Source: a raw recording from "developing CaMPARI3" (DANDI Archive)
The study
CaMPARI is a fluorescent calcium sensor that violet light converts permanently from green to red while calcium is high. Its fluorescence also dims reversibly on binding calcium, the opposite sign to GCaMP. CaMPARI1 and candidate variants were expressed in mice with viral vectors and compared by two-photon imaging of living visual cortex.

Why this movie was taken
One of many recordings made to compare variants. Mouse phpV18-1 (P60, sex unknown) expresses CaMPARI1 variant 18 after retro-orbital injection of a PHP.N-capsid virus. Visual cortex, 70 µm deep by the recording's name, 950 nm excitation, during visual stimulation of unrecorded type and timing. Left: fluorescence, fixed contrast. Right: same area, dimming below each pixel's 85th percentile in this clip, in noise units (1 black, 13 white), so a calcium rise would appear white. 150 frames, 0 to 59.6 s, 0.4 s apart, each averaging 12 raw frames; smoothed in time and space. A 172x172 px crop of a 512x512 field, enlarged 2-fold; crop and excerpt were placed using the authors' traces, so not a random sample. Scale not recorded; possibly rotated or mirrored. Motion and bleaching uncorrected: flickering mottle is noise, and movement, bleaching, stray light or vessel shadows can also show.

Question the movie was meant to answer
Does this variant's fluorescence change over time during visual stimulation, and if so where and when?

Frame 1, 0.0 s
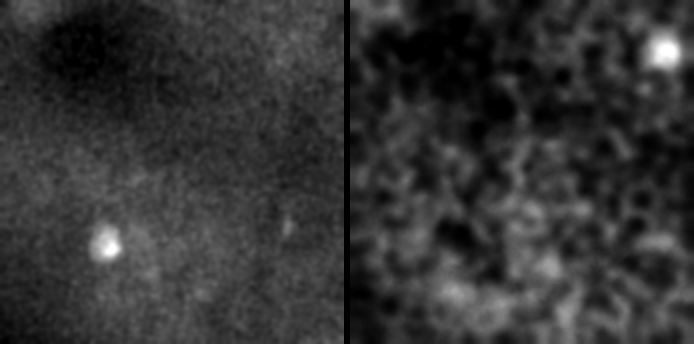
The tissue is superficial visual cortex of a living mouse. At a recorded depth of 70 µm it is probably layer 1, where axons and apical dendrites form dense neuropil around few cell bodies. Spiking and synaptic input open calcium channels, and pumps and buffers then clear the calcium. CaMPARI dims when it binds calcium, so a neuron driven by the visual stimulus should darken, then recover as calcium falls; the recording asks whether variant 18 does this.

At the start, weak diffuse fluorescence suggests sensor spread through neuropil. One compact round body stands far above it, perhaps a strongly expressing soma, though an autofluorescent cell is possible. It shows almost no dimming, so it is near its own bright level and gives no sign of raised calcium. The large dark patch is probably a vessel or its shadow.

The strongest dimming is a compact spot at the opposite corner of the field, where fluorescence shows no distinct bright body now. That place must be brighter at other times in the clip: a cell there may hold high calcium now, or a bright object may move in later. The neuropil around and below the bright body is mildly dimmed, in patches; a single frame cannot separate calcium from noise or tissue movement.

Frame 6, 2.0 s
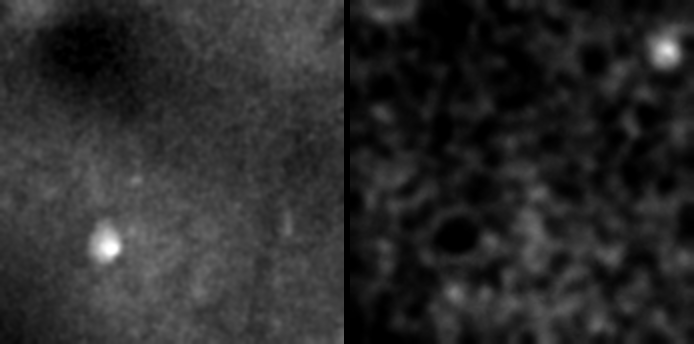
The neuropil recovers from its mild dimming over these two seconds. The signal fades progressively across most of the field and the raw fluorescence rises slightly, leaving weaker patches beside and below the bright body. Falling calcium after shared synaptic activity would do this, since CaMPARI brightens as it releases calcium. However, the bright body also changes outline, becoming taller and more tapered, while a small punctum above it sharpens and a thin process across the field lengthens. Such changes in form suggest that the tissue is shifting through the focal plane, so brain movement probably contributes and may explain much of the recovery.

The bright body is now at its own bright level across its whole profile, with no sign of raised calcium. The corner spot behaves differently: it stays strongly dimmed and weakens only slightly, with still no distinct body in fluorescence. Its persistence while the neuropil recovers argues for a local cause, either sustained calcium in one cell or an object out of focus.

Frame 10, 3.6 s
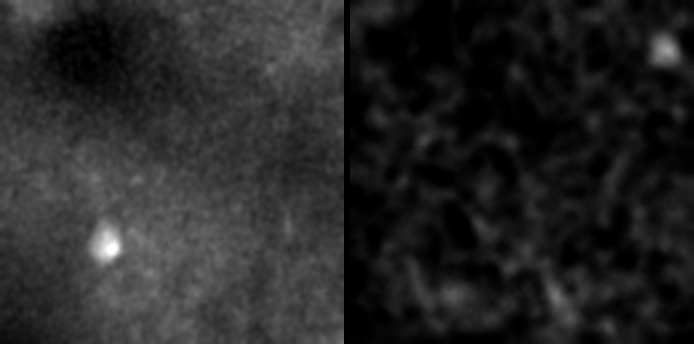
The neuropil keeps recovering, but more slowly: the broad dimming beside and below the bright body thins out, leaving mottle not far above the noise, while raw fluorescence is still creeping up. Calcium clearance would restore CaMPARI this way, but tissue settling in depth would too. The thin process across the field becomes fainter as a new punctum shows in the upper neuropil, so some refocusing probably continues.

Against this recovery, two narrow streaks dim locally. A short one low in the neuropil emerges by 2.8 s, is strongest near 3.2 s and persists; a longer, fainter oblique one shows over the same period. Their shape suits dendrite or axon segments, so local calcium entry is possible, but a neurite slipping out of focus would give the same line, and both are weak.

The corner spot holds until 3.2 s, then weakens slightly without any distinct body appearing, so its cause remains unresolved. The bright body stays near its bright level, with no sign of a calcium rise.

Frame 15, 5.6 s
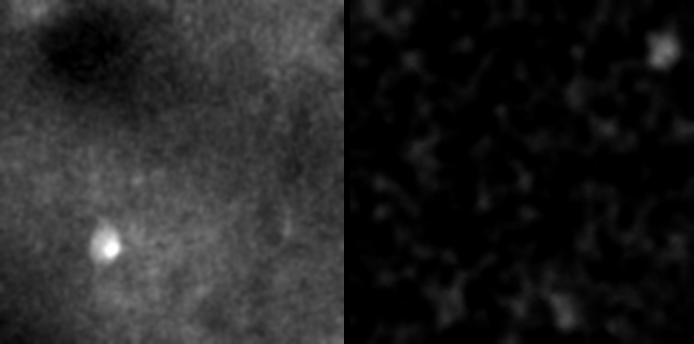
The neuropil is still recovering. From about 4.4 s the residual dimming thins out across the field, and by 5.6 s little of it is left, although raw fluorescence has not levelled off and is still rising. Bleaching cannot brighten tissue. Falling calcium would, as CaMPARI releases it. A slow change in focus could contribute: the bright body becomes rounder, and a narrow dark band, perhaps a small vessel or its shadow, stands out better near the thin process.

The long oblique streak is lost by about 4.4 s, too briefly and weakly to assign to calcium. The short low streak persists but fades into a blunter patch, which weakens the case for a single active neurite. The corner spot remains dimmed and still shows no distinct body. It brightens only as much as the neuropil around it, so whatever lowers it locally has not yet begun to lift. The bright body shows no calcium rise.

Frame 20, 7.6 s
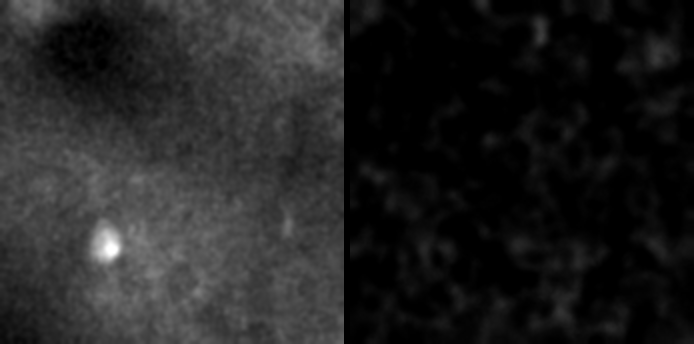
The corner spot finally recovers: it stays dimmed through 6.0 s, weakens sharply by 6.4 s and is almost gone by 6.8 s, when a diffuse bright patch stands about 40% above its surroundings. Falling calcium in a cell or dense group of processes could produce this, as CaMPARI brightens on releasing calcium. The neuropil peaks at the same moment, 6.8 s, while the bright body hardly changes, so stronger excitation of the whole field is not the cause. Tissue movement remains possible: the thin process sharpens, and a small dark round profile appears below the bright body, perhaps a capillary or unlabelled cell coming into focus.

The recovery then reverses quickly. From 7.2 s the neuropil and the corner begin to lose fluorescence together, and by 7.6 s mild patchy dimming is back across the field. Several seconds of slow brightening followed by an abrupt drop is the shape expected when calcium clears slowly and then enters the neuropil suddenly, as at a stimulus onset, but a single such drop cannot show that. The bright body shows no calcium rise.

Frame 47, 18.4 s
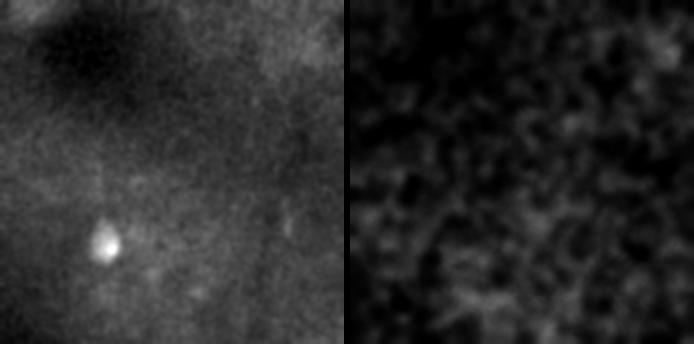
The neuropil drops, slowly recovers, then drops again, while the bright body dims strongly on a different schedule. The neuropil has lost about 13% of its light above background by 8.4 s. It stays low until about 12 s, rises to a peak near 14.4 s and falls by a similar fraction by 16.4 s, each fall faster than the recovery. Repeated calcium entry into axons and dendrites with slower clearance would give this pattern in CaMPARI.

The bright body is at its bright level at 11.6 s, lowest at 12.8 s and mostly recovered by 14.4 s; it is lowest again near 16.4 s and almost back to baseline by 18.4 s. Each time it loses roughly a third of its light above the neuropil, a large loss. If it is a soma, two bursts of calcium entry, each cleared within seconds, would fit. Focus shift remains a serious alternative: the loss is greatest in the body's brightest lower part, and a faint patch below it becomes clearer during both episodes. Its sideways shift is less than a tenth of its width, so movement would have to be in depth.

The corner spot's earlier recovery was temporary. It dims with the neuropil from 7.6 s, is lowest near 10 s and stays dim to 12 s, then brightens as the body first dims; such opposite changes suit tissue movement or separately active cells.

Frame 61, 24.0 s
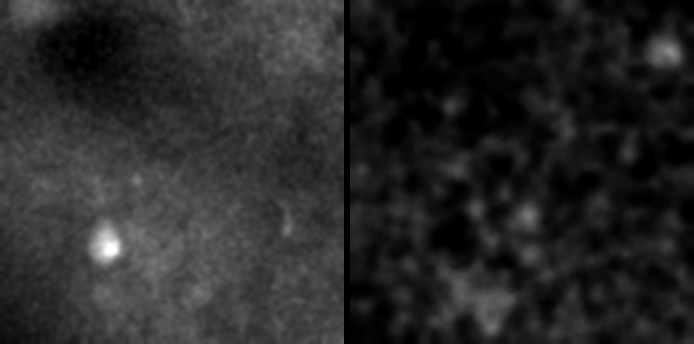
The neuropil repeats the same cycle a third time: it brightens slowly from about 18.4 s, peaks near 21.6 to 22.0 s, and loses about 16% of its light above background by 23.6 s, most of it within a second. Peaks near 7, 14 and 22 s are 7 to 8 s apart. A slow fall in calcium followed by synchronous entry would do this, and a repeating visual stimulus could pace it. Light added to the image is an unlikely source: it should lift the dark vessel-like area as much as the neuropil, but that area rises by only a small fraction as much. Dimmer excitation would darken the bright body in proportion, yet it loses much less than the neuropil. Dilating vessels remain possible, since gratings also lower the signal of calcium-insensitive GFP in mouse visual cortex (PMC12119086).

The corner spot loses its dimming and stands out as a compact bright patch by 22.0 s, about as wide as the bright body. By 24.0 s that patch has faded by more than a quarter, further than the neuropil around it. Local calcium entry is possible. However, the punctum above the bright body is again distinct and the thin process longer, as at 2.0 s when the corner was also dim, so a shift in focus may contribute. The bright body stays near its bright level, so its two episodes have not recurred in these frames.

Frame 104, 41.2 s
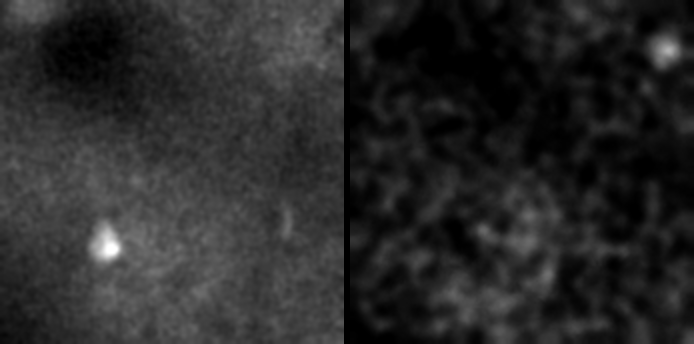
The neuropil goes through two more cycles, and the bright body dims in each. The neuropil brightens slowly to about 29 s, falls unevenly by 32.4 s, then rises to its brightest level so far at 38.0 s and loses about a fifth of its light above background by 41.2 s. Peaks near 7, 14, 22, 29 and 38 s keep an interval of roughly 8 s, which suits an external pacemaker such as a repeating stimulus. The vessel-like area again brightens far less than the neuropil, so added light does not explain the cycle; calcium in the neuropil or a stimulus-linked change in blood volume could.

The bright body dims from about 27 s, is lowest near 28.8 s and has mostly recovered by 31 s; it dims again, briefly, at 39.2 s and recovers by 40.8 s. Both times the neuropil is near a peak, so neither a shared calcium rise nor weaker excitation explains the loss.

The corner spot is a distinct bright patch from about 27 to 31 s, its brightest of the clip so far. It dims from 32 s, is lowest at 36 s, is bright again by 38.4 s and dims by 41.2 s. It is thus brightest just when the body dims, as between 12 and 18 s, and the faint patch below the body is also clear at these times. A recurring small shift in depth would link all three, though separately active cells remain possible.

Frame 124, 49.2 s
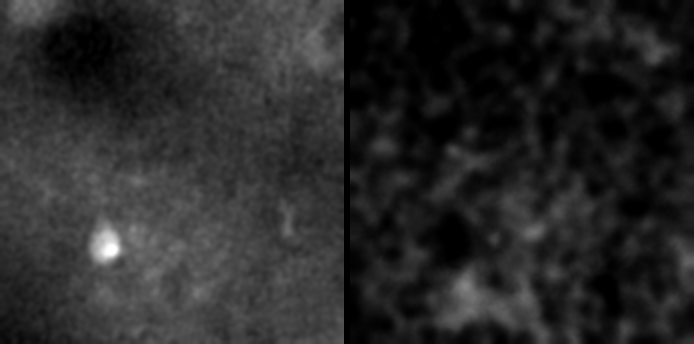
The neuropil repeats its slow recovery and fast loss: patchy dimming persists at 42.4 s, is almost absent from 44.0 to 46.4 s, and returns by 48.0 to 49.2 s. Fluorescence climbs for about five seconds to a peak near 46.6 s, then loses about 16% of its light above background in some two seconds, while the bright body loses much less. Slow clearance and sudden entry of calcium would have this shape. The tissue also changes form: the bright body is tapered at 42.4 s and rounder by 46.4 s, the thin process fades and then partly returns, and the small dark profile below the body reappears near 44 to 45 s, as it did around 7 s. Slight refocusing therefore accompanies the cycle, but by itself it explains a steady rhythm in diffuse neuropil poorly.

The corner spot recovers with the neuropil and forms a bright patch by 46.4 to 48.0 s, then dims mildly. The bright body does not dim while the corner is bright, so their opposite pairing is not consistent. By 49.2 s the neuropil just below the body dims most; local calcium entry is possible, but the patch is weak and diffuse.

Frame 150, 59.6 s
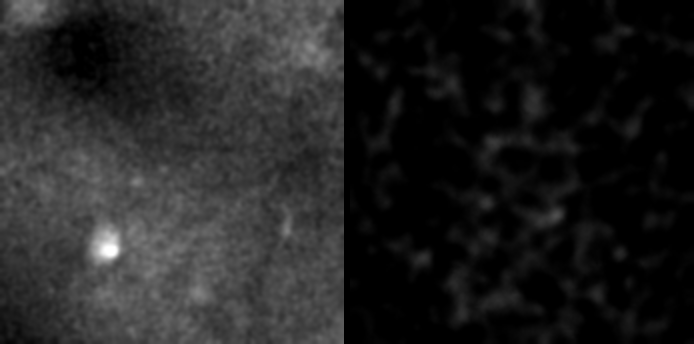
The neuropil completes another cycle: it recovers from 49 s, is at its brightest from 52.8 to 54.8 s, and drops again by 56.4 s before a slow, uneven recovery to 59.6 s. Peaks near 7, 14, 22, 29, 38, 46 and 54 s give a period of 8 s. Published CaMPARI recordings in mouse visual cortex used 4 s drifting gratings separated by 4 or 8 s of grey (PMC9871923), so an 8 s stimulus cycle is plausible here, with each fast drop probably marking an onset. The dark vessel-like area and the bright body hardly follow the rhythm, which argues against display light or varying excitation. Calcium entry into neuropil is the simplest remaining cause, but vessels dilating with the stimulus could add to it.

The bright body dims weakly from 52.8 to 54.8 s while the neuropil is brightest. The loss forms a crescent along one side, then a triangle higher up, and the body's centre shifts slightly at the same time, which suits movement better than calcium rising throughout a soma. The patch of neuropil below it regains its brightness by 52.0 s. The corner stays bright until 54.8 s, dims modestly at 56.0 s and recovers by 58.8 s. The neuropil's rhythm is thus the most convincing response, the corner spot a possible local one, and the bright body the least convincing.

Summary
In superficial cortex, probably layer 1, synaptic input and spiking let calcium into neurites and cells, and pumps clear it. CaMPARI dims as calcium binds and brightens on release. The neuropil began at its dimmest, rose until 6.8 s, then cycled with a period of 8 s: slow recovery to bright peaks near 7, 14, 22, 29, 38, 46 and 54 s, each followed by a loss of about 11 to 19% of its light above background, usually within one to three seconds.

The corner spot, about as wide as the bright body, was strongly dimmed at 0 s and recovered by 6.8 s. It dimmed again at about 8–13, 18–20, 23–26, 32–37, 40–43, 48–51 and 55–59 s, always at the same place, with its brightest spell near 27–31 s. Its drops usually began with those of the neuropil but were often deeper. The bright body dimmed strongly at 12.8 and 16.4 s, moderately at 28.8 s, and weakly at 39.2 and 52.8–54.8 s, without following the 8 s cycle. The neuropil ended slightly brighter than it began, so bleaching did not dominate. Small changes in focus probably contributed, especially to the bright body.

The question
Probably yes for the neuropil, with the cause not proven. Its fluorescence dims throughout the field every 8 s, fast down and slow up, as expected if calcium enters with a repeating stimulus. Another recording from this mouse, at 140 µm, has the same 8 s period at the same delay from the start of recording, so the rhythm is probably locked to the stimulus program. Published CaMPARI work used 4 s gratings with 4 or 8 s of grey between them (PMC9871923), though the timing here is unknown. Display light is unlikely, because the vessel-like area hardly changes. A change in excitation is unlikely, because the bright body follows the cycle by only about 2%. Vessel dilation is the main rival: gratings also lower calcium-insensitive GFP signal in mouse visual cortex (PMC12119086). The corner spot may add a local response; the bright body shows none that can be separated from movement. The crop was also chosen using the authors' traces, so it cannot show how common such changes are.

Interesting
1. The neuropil's 8 s cycle is the strongest signal, and is weak or absent in four recordings from other mice. It could report stimulus-driven calcium in axons and dendrites, or blood volume. Confidence is high for the rhythm, moderate for stimulus locking, low to moderate for calcium. In the 140 µm recording the bright cell and neuropil dim by similar fractions, which a shared optical cause would also produce. Test: align dimming to stimulus onsets, include blank trials, and image a calcium-insensitive label in the same mouse.

2. The bright body tends to dim when the corner spot is bright or brightening, at 12.8, 16.4, 28.8, 39.2 and about 53 s, but not at 22 or 47 s. A faint patch below the body brightens as the body dims and as the corner brightens. Separate cells might prefer different stimuli, or a small depth shift might lose one while gaining the others. I favour the depth shift, with moderate confidence. Test: image several depths rapidly during different stimuli.

3. The corner spot dims more in some cycles than in others, most at 0, 10, 36 and 41 s. A cell tuned to some stimuli would vary like this, but so would slow changes in focus. Confidence in a cell response is low. Test: sort the cycles by stimulus and ask whether the depth of dimming repeats, with focus tracking.

